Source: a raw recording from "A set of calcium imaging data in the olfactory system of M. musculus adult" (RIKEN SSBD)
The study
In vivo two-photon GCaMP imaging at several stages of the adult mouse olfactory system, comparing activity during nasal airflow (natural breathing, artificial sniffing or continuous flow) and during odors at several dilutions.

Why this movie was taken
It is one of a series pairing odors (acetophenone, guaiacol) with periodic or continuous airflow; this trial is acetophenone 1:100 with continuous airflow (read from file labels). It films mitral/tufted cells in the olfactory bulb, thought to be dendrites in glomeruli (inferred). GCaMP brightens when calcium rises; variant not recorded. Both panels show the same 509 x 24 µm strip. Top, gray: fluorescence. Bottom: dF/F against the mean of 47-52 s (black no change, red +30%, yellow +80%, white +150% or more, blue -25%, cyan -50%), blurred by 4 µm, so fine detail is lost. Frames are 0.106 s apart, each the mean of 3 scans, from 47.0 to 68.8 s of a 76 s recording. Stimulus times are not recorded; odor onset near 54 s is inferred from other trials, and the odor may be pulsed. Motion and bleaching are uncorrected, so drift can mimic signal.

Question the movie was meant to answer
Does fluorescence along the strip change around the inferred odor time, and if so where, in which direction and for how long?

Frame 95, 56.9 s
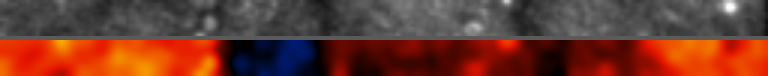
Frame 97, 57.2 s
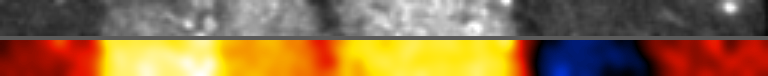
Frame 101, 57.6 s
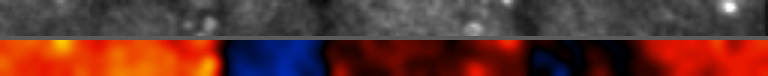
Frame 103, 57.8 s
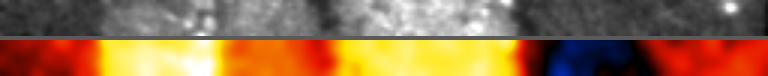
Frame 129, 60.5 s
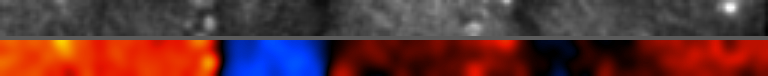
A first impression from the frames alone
One glomerulus-like domain goes from strong excitation to suppression that outlasts the volleys by about 8 s, and its spontaneous activity goes quiet. Seen: the first patch is among the first to fire (peaks near 95% in volleys 1-2), then its peaks shrink to about 26%. Its troughs sink from about -6% (56.9 s) to -11% (57.6 s) and -24% (60.5 s). After the last volley it sits about 30-43% below its pre-odor mean until the movie ends, easing only from about 66.3 s. Its spontaneous swings shrink from about 3% to 0.5%, while the second patch returns near baseline. Inference: GCaMP cannot fall below its mean unless ongoing calcium entry is lost or the tissue leaves focus, so much of this domain's resting fluorescence was probably activity-dependent. The sensory axons may have gone silent after strong drive, or periglomerular inhibition may be long-lasting. The notes report the same suppression after another acetophenone trial and none after guaiacol, so a receptor-specific effect is likely.

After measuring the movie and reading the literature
A smell silences then flips one glomerulus
After acetophenone strongly excites one glomerulus in a mouse's olfactory bulb, it stays dim and nearly silent for at least eight seconds in steady air (2 of 2 trials), and in pulsed air (2 of 2 trials) its rhythm comes back roughly opposite in timing to before.

The tests that would name a cause (sensory-axon imaging, GABA block, odor measured at the nose) cannot be run on these files; what follows is one glomerulus in one field.

Acetophenone pulses drive the first patch hard, but each volley is weaker: peaks fall from 172% to 46% above baseline while the adjacent patch stays near 180%. When pulses stop, it sinks to about 71% below its earlier level on the offset-subtracted gray scale. Every frame after 61.5 s, 70 of 70 in each of the two continuous-flow acetophenone movies, is below the dimmest baseline frame. Its shared fluctuations vanish for at least three seconds, while the same test still finds them in both neighbours; some return by 68 s. Landmarks elsewhere do not move, so this is best read as lost calcium activity. In 2 of 2 guaiacol trials the patch dips only during pulses and is back at baseline over 61.9-65.9 s.

The periodic-airflow trials, not in the first reader's description, change the picture. The same decline builds up, reaching -77%, but the mean recovers in about 3 s, so an eight-second suppression is not general. The returning rhythm has the wrong timing. In 22 of 22 baseline cycles the patch is within 90 degrees of the second patch; in 22 of 22 cycles after the odor it is beyond 90 degrees, while the third patch keeps its relation in 44 of 44. The angle drifts by about 40 degrees, the amplitude fades, and the mean falls again to about -42%. The rhythm fills nearly the same map as before.

The simplest account is that acetophenone removes sensory input that sustains this glomerulus, and that another drive, perhaps odor lingering between clean-air pulses, shows when air is pulsed. The strongly driven flank acquires the same late phase, and published work favours reduced input for most M/T suppression and peripheral habituation. Against it, the new rhythm is larger than the native one, the native one could survive masked by an opposing drive about twice its size, and milder after-suppression appears in the third patch (-23%, periodic) and, late, in the second after guaiacol. Inhibition timed with the second patch is a serious rival: guaiacol reveals a fast suppressive influence.

Post-odor suppression of odor-excited glomeruli, acetophenone included, is known (PMC13066794). What remains possibly new is its dependence on airflow mode and the phase reversal. The probable source paper could not be read, and its Figure 8 or S8 may show either. A periodic clean-air and guaiacol control with axon imaging would decide.

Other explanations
1) Long-lasting bulbar inhibition (periglomerular or presynaptic): about 0.35. For: in 2 of 2 guaiacol trials P1 dips up to 40% per pulse, anticorrelated with P2 one frame later (r -0.94, -0.88; the 0.6 s period makes the lag ambiguous, as r is +0.8 at -2 frames), so a fast suppressive influence exists; inhibition in phase with P2 could make the reversal. Against: P1 is not clamped under periodic air (peaks above baseline peaks at 63-65 s). 2) M/T after-hyperpolarisation or calcium extrusion: about 0.1; does not readily give a reversal. 3) Focus, motion, bleaching or display: below 0.03; neighbours unchanged, landmarks fixed, repeats by odor, full airflow response later. No calcium-insensitive label exists to finish this test. 4) An overlapping structure unmasked: small; the reversed rhythm has nearly the same P1 core map as the native one (r 0.86-0.87, against 0.88-0.92 pre-pre), but it extends left into the flank.

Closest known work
Nearest: PMC13066794 (passages opened): mouse M/T glomerular dendrites, GCaMP6f, awake, acetophenone among odors; glomeruli excited by odor are suppressed after it and odor information persists for seconds. Same compartment and sign. Differs: population analysis, no artificial airflow in the passages. Left as new: the dependence on airflow mode and the post-odor phase reversal in one glomerulus. Others opened: PMC8059884, glutamate and calcium suppressed together, scored only to 500 ms after offset; PMC4585128, minutes-long peripheral habituation of odor responses, not resting signal; PMC7378796, sniff-locking and odor-time phase shifts, no post-odor reversal in passages read; PMC13116878, basal activity driven by spontaneous and airflow-evoked sensory spiking; PMC6597857, inhalation-linked suppression; PMC7335155, odor antagonism in sensory neurons; PMC3610170, habituation in M/T glomeruli.

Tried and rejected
Motion by registration and repeated frames (none). Photon noise as the cause of quieting (rejected by split-column covariance with P2/P3 as positive controls). Excitation strength alone (P2 fires as strongly to both odors without the same drop). Spill from the flank as source of the reversed rhythm (0.14 in P1, 0.05 in flank). Processing: averaging 3 scans gives about 5.7 frames per 0.6 s cycle, enough to resolve the rhythm, and relative phase between patches in the same frames cannot be shifted by it; the 4 um blur cannot create a change over a patch about 50 um wide; the reversal is in both gray and dF/F panels, though both derive from one recording. The excerpt ends at 68.8 s, so recovery is unseen; extrapolation to 76-79 s is only indicative.

